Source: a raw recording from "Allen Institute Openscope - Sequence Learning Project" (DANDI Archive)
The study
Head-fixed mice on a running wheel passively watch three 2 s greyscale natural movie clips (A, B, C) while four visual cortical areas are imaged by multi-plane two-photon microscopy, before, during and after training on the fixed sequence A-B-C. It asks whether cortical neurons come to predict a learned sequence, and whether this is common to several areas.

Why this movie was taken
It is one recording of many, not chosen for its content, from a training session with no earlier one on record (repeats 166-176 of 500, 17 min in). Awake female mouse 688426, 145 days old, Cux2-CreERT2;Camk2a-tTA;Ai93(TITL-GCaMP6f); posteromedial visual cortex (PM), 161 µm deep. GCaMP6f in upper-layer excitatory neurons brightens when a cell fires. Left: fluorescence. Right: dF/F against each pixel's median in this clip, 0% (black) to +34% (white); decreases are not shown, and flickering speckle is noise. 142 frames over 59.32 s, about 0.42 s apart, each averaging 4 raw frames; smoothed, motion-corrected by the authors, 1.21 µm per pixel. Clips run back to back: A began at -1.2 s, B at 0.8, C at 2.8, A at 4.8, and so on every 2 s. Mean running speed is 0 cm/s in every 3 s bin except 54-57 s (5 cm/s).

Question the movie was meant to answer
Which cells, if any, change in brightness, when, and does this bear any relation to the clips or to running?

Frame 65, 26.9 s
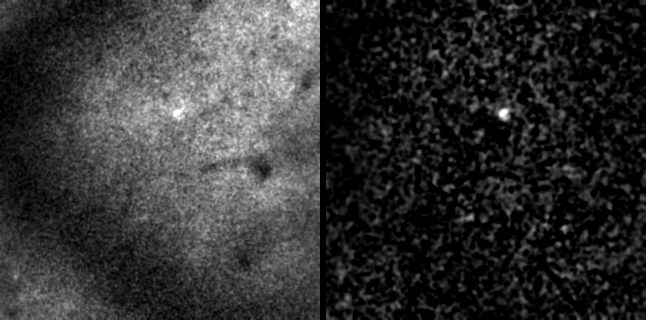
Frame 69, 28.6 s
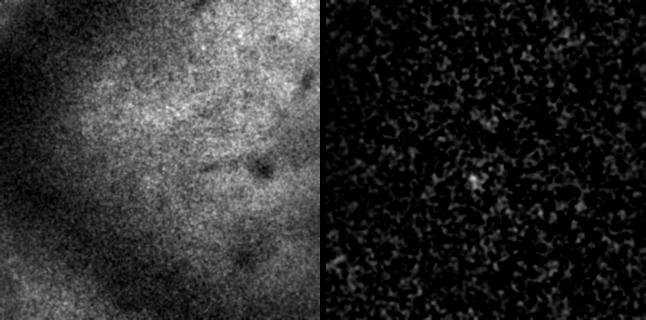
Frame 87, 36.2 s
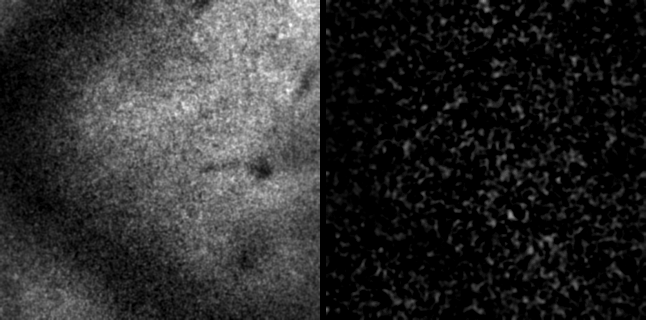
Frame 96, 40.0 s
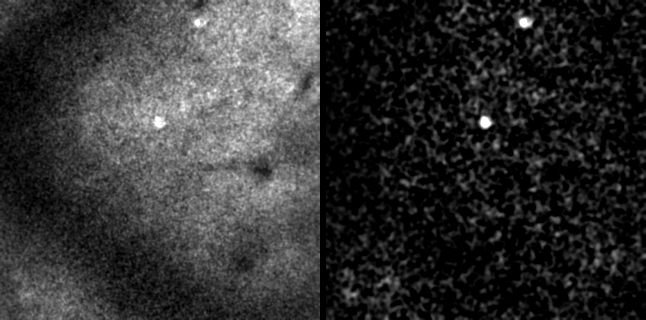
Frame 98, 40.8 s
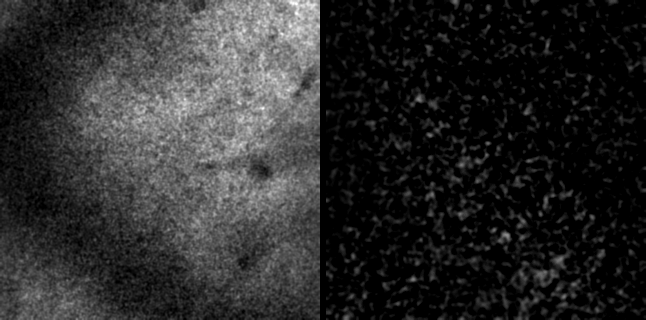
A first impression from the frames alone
Several cells with different clip preferences weaken together over one A-B-C cycle in a still mouse. Seen: at 32.0 s the B cell by the vessel is only modestly raised and the corner cell barely. The C-linked soma then has its only failure (32.8-34.8 s), and the A-linked cell is faint at 36.2 s after firing strongly at 30.3 s. The dF/F background at 33.7 s is among the darkest in the sheets. The B pair is strong again at 37.4 s, and the next C response is late (1.2 s) but saturating. Inference: a shared low-gain state of several seconds, such as reduced arousal, eye closure or gaze shift, rather than independent failures. The partner cell still firing at 34.1 s argues against complete loss of input.

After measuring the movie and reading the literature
One cell skipped once; the network did not
In a resting mouse re-watching the same three clips, one dependable visual cell failed on 1 of 10 repeats and another gave its weakest response, but at least six other cells responded normally in that cycle, so this looks like ordinary variability and not a weakening of the whole network.

The decisive tests, eye position, pupil, eyelid, the simultaneous planes and all 500 repeats, cannot be run here. What can be tested speaks against the first reader's shared low-gain state.

Two of the four named cells were at their weakest in this cycle. The C soma gave 9% on the 32.8 s trial against 32-44% on the other nine, with or without surround subtraction, and the vessel-side B cell gave 12%, its lowest of ten. The corner B cell and edge A cell were as weak on other trials. Six other cells tuned to B, C or A responded typically or strongly in the same cycle. Over 16 reliable cells the cycle's mean rank is 5.06 of 9 (chance 5), and amplitudes are uncorrelated between cells before running starts (mean r -0.02).

Evidence the other way: the six most reliable cells alone make this the lowest cycle (p=0.025), but p=0.20 once any cycle could have been picked. The test finds an injected four-fold loss and a strong running-linked gain in the same mouse next day (r=0.93), but is marginal for a two-fold loss. A large field-wide loss is therefore excluded; a mild one is not.

The dark background is real but short. Frame 80 is the dimmest of 142, about three frames long, recovered by 34.1 s, and is the spatial inverse of a natural neuropil peak (r -0.76), so it is probably neural. Grey onsets in the same mouse produce dips, though only 1 of 7 as deep. I had read the C soma's failure as a result of this dip, such as a blink. The direct test did not bear that out: of three C cells due to peak in the dip, one failed, one was slightly low and one was high, and dip depth does not predict amplitude in this or three other movies. The coincidence remains, so I keep this at about 25%.

Could processing have made it? The right panel hides decreases, so a small dip makes it look empty; this explains the dark sheet at 33.7 s. Averaging four raw frames (0.42 s) can blunt a peak, but not turn 32-44% into 9% held over three frames. The one-minute excerpt gives only ten trials per clip and invites choosing one odd cycle. A small axial shift is not excluded.

The best account is ordinary cell-by-cell variability (about 55%). Movie responses with precise timing but stochastic, variable amplitude are already described in mouse V1 (PMC8397750); all that is added is an example in PM, in one mouse.

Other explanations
(a) Shared multi-second low gain or arousal, as proposed: about 12%. Tests came out against it or null. For: in only the 6 most reliable cells (threshold chosen after the fact) this is the lowest cycle, mean rank 2.8, p=0.025; p=0.20 after allowing for any cycle. Power: an injected four-fold loss is detected (p=0.0003); a two-fold loss is marginal (p=0.017; 0.13 for any cycle), so a mild shared change is not excluded.
(b) A brief (about 1 s) loss of visual drive, such as a blink or gaze shift: about 25%. The test it needs came out against it: of 3 C cells whose usual peak falls in the dip, 1 failed (0.25 of median), 1 was mildly low (0.79) and 1 was high (1.54). C soma amplitude against dip depth is not significant (rho 0.54, p=0.11; 0.37, p=0.33 without this trial). Median rho over cells is 0.32 here (11 of 17 positive), 0.09, -0.06 and 0.03 in three other movies. The C soma's small response also starts at frame 80, during the dip. For: the exact coincidence; C-trial minimum -2.7% against no lower than -0.7% on the other 9; grey onsets in the same mouse give a mean dip of -1.1%, but only 1 of 7 is as deep (-2.9%).
(c) Axial shift or imaging artefact: about 6%. Image structure at frame 80 is normal (1.04 of mean), but there is no depth stack.
(d) Sequence prediction or adaptation: about 2%; nothing singles out this repeat.

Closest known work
Nearest: PMC8397750 (opened): mouse V1 L2/3 movie responses are precisely timed but stochastic episodes with variable gain. Same: the behaviour seen here. Differs: V1 and weeks. What is left as new is only one example in PM.
PMC4534383 (opened): shared multiplicative and additive variability in V1, including quietly awake mice. It is the idea tested; we do not find it here.
PMC12021030 (opened): stationary mice show multi-second arousal cycles in encoding. Close to the first reader's inference; uses spikes and pupil.
PMC10506534 (opened): saccade-responsive cells, including Cux2;Ai93; 12% of those are suppressed. Has the eye tracking we lack.
PMC7018721 (opened): variable single-cell responses to natural images in V1.

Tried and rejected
- Shared gain at five reliability thresholds, with and without the running cycle: not significant for any-cycle choice. Across all cycles the shared-variance p is 0.46 in 16 cells without the running cycle, 0.08-0.09 with it; 0.034 (with) and 0.076 (without) in the 6-cell subset.
- My own first reading, that the dip explains the failure: demoted after a check.
- Positive controls: injected gain loss; same mouse a day later with running (23 cells, amplitude against speed r=0.93). In the other running movie close detections may inflate p=0.001; 19 separated cells give r=0.55 with speed over 9 cycles.
- Lateral motion and uniform brightness change.
- A check failed on a library argument; rerun as a check.

